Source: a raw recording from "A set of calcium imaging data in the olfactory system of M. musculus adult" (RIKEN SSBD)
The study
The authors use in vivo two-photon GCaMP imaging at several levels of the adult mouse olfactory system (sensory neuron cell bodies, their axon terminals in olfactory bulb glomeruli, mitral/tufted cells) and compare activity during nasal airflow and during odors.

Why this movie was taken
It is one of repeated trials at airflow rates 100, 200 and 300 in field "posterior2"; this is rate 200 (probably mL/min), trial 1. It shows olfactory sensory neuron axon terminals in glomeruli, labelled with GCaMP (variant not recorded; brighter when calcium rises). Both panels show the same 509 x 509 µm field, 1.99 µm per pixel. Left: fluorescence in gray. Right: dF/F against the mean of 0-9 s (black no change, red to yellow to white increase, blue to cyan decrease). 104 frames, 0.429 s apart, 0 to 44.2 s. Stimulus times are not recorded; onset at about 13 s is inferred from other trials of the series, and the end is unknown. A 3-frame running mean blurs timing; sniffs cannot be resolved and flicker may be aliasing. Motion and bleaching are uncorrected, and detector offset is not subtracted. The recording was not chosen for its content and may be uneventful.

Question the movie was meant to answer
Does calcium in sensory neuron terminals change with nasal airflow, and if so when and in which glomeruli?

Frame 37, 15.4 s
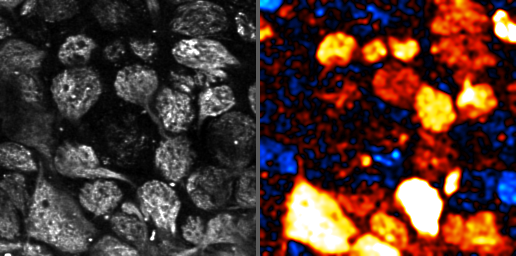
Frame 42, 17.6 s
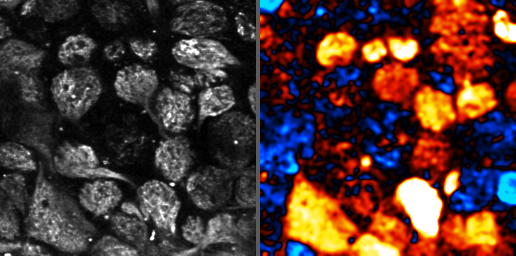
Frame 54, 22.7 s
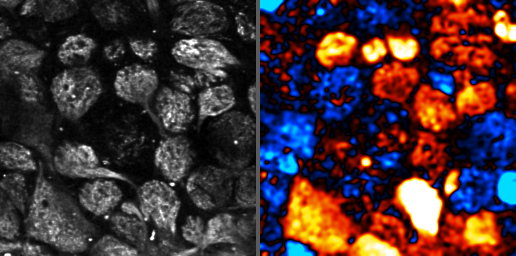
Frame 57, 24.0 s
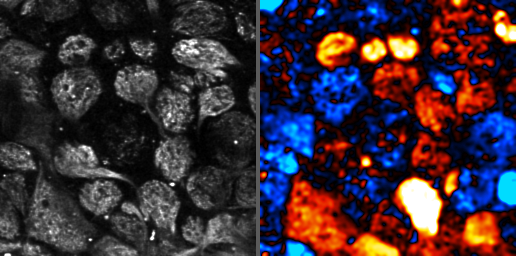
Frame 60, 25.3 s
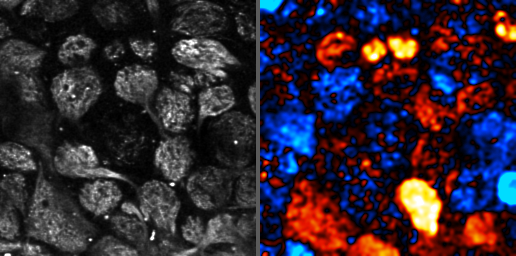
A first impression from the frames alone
A glomerulus falls during the inferred airflow, then rises at its end and stays high (off-response or rebound). Frames: its terminals dip from about 15 s, recover from 24.9 s, exceed baseline from about 25.7 s starting near the field edge, and stay raised to 44.2 s. The swing changes sign just as most responders lose calcium. The summary reports that it recurs in the other trials examined. Inference: sensory neurons may rebound after suppressed firing, presynaptic inhibition may be released, or these receptors may detect air change or residual odor at flow offset. Sustained off-type calcium in the sensory terminals themselves would place off-coding before the bulb's second-order neurons. Caution: a thin streak in this glomerulus is already slightly positive around 10-14 s, before and at the inferred onset, so it may be sensitive to displacement.

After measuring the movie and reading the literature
Nerve endings dim during airflow, brighten afterwards
In one cluster of smell-nerve endings in a mouse's olfactory bulb, the calcium signal dropped while air probably flowed through the nose in all six recordings checked, then rose about a second after other clusters began to switch off, ending clearly above its starting level in five of the six; the cause is untested.

What is untested comes first. Flow duration was never varied, no valve, pressure or breathing trace exists, and there is no calcium-insensitive marker. An off response is therefore inferred, and its cause is open.

What is seen is one glomerulus at the left edge of one field. Its signal falls about 17% during presumed flow, turns upward near 24.5 s, crosses baseline near 26 s and stays 17-27% above it to the end of this movie. All visible parts take part, structure is preserved and displacement is at most a fifth of a pixel. The dip and upturn occur in six of six movies; the mean afterwards exceeds baseline in five of six, and by more than 20% in four. One trial at 300 does not overshoot (z 1.3). By 42-44 s the signal has fallen to +6% in the rate-100 trial and to +4 and -5% at 300, so the long plateau belongs to the three trials at 200. Frame averaging, gamma and detector offset could change timing by a frame or amplitude, but not create this sign change.

Responders begin falling at 23.4 s and the target turns up at 24.6 s, so the two are not simultaneous as first written. A further test went partly against my first reading. Other suppressed regions turn up at about the same time, so the lag may be ordinary recovery. Two onset responders also show a second rise, but it grows with flow rate while the target's shrinks; a shared drive is not supported. A neighbouring suppressed region overshoots weakly in two of six movies. What remains distinctive is size: +41% after rate 100, +21 to +27% after 200, and +8 and +2% after 300, while more strongly suppressed regions stay below baseline. Rate is confounded with unknown trial order and a drifting baseline, and in the rate-100 trial recovery starts before the presumed flow end.

I lean towards a receptor-specific drive returning when forced flow stops, at about 40%; intrinsic rebound, a delayed onset response and disinhibition are not excluded.

The record carries no paper, and the likely source, Iwata et al. 2017, could not be read; it may plot this movie. The nearest paper opened, PMC6768483, shows mouse sensory-neuron glomeruli that lose breathing responses under clean air and are activated when vacuum returns. PMC13066794 shows suppression then rebound in mitral/tufted glomeruli. Left as new is the long above-baseline phase in sensory terminals and its possible inverse relation to flow: a modest new case of a known kind. Varying flow duration, with nasal pressure logged and rates interleaved, would decide.

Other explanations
Intrinsic post-inhibitory rebound of these sensory neurons: about 25%. For: dip precedes rise in 6 of 6; upturn time is like that of other suppressed ROIs. Against: overshoot is largest at 100 and least at 300, although the dip is at least as large at 300; deeper-suppressed glomeruli do not overshoot.
Release from presynaptic (GABA-B/dopamine) inhibition: about 12%. For: common recovery time among suppressed glomeruli. Against: release alone returns to baseline, not to +20-40%.
Delayed response to flow onset: about 15%. For: duration never varied; in 100_3 recovery begins before the presumed end. Against: the main upturn follows the responders' fall in 6 of 6 trials and is not earlier at higher flow.
Motion, focus, bleaching, detector or field-edge artefact: about 5% for the sign-changing swing. Against: whole-field displacement at most 0.2 px, local at most 0.08 px, spatial correlation with baseline 0.92-0.98 over the six movies, all sub-regions agree, neighbours differ. Axial shift has no marker control.
A carried-over after-effect of earlier trials shifting the baseline could change the size of the overshoot, including its apparent rate dependence; not separable here. About 3% as the sole cause.

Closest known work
Nearest: PMC6768483 (Baker et al. 2019, opened), OMP-GCaMP6f sensory-neuron glomeruli of the mouse. Same: a ventral glomerulus of the lateral bulb mostly lost its breathing response during clean-air delivery and was strongly activated when vacuum returned, depending on air and vacuum flow and attributed to pressure; 50.6% of lateral glomeruli responded more to removal of 0.1% odor than to its onset. Different: external air and vacuum in freely breathing mice, breath-linked signals, said to be absent in the dorsal bulb. Left as new: a fall below baseline followed by an above-baseline rise lasting tens of seconds in one of our glomeruli at rate 200, and the possible inverse relation to preceding nasal flow.
PMC13066794 (opened): suppression then rebound in mouse mitral/tufted glomeruli after odor; the authors say sensory neuron inhibition is unlikely to be the sole cause.
PMC3578271 (opened): OFF responses in mouse juxtaglomerular cells, proved by varying odor duration; second-order cells.
PMC6597857 (opened): small post-odor transients attributed to incomplete clearance; supports residual odour.
PMC7335155 (opened), PMC3027679 (opened), PMC12506969 (opened): passages retrieved show no sensory-terminal offset rise.
PMC6596515 (Wu et al. 2017): tried, not in the open collection.

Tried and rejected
Motion or focus as sole cause: displacement, sharpness and spatial correlation give no support. Edge-only or streak-only origin: rejected; pre-onset wander is +2.7% here, +3.4% in 200_4, negative in 200_2 and 100_3. Spread from the edge: not reproducible. Generic overshoot of suppressed glomeruli: not seen, with one weak exception in 2 of 6 movies. In the seven automated regions suppressed in at least 5 of 6 trials, only the one containing the target exceeds +10% in at least 4; that region is larger than the target. My earlier argument for a drive shared with two onset responders: tested in a check and dropped, since rate dependence is opposite. My earlier argument that the lag is distinctive: dropped, since other suppressed ROIs turn up at about the same time. Saturation is at most 0.7% of ROI pixels in the movies printed; no repeated frames.
Could processing have produced it? The 3-frame mean can move an onset by about one frame (0.43 s), not create a sign change over 10-20 s. Gamma and 8-bit coding distort amplitude; gamma was inverted. Unsubtracted offset rescales dF/F but does not reverse its sign; local-background subtraction left it. Field-edge excerpting hides the rest of the glomerulus. A single optical plane leaves axial shift open.

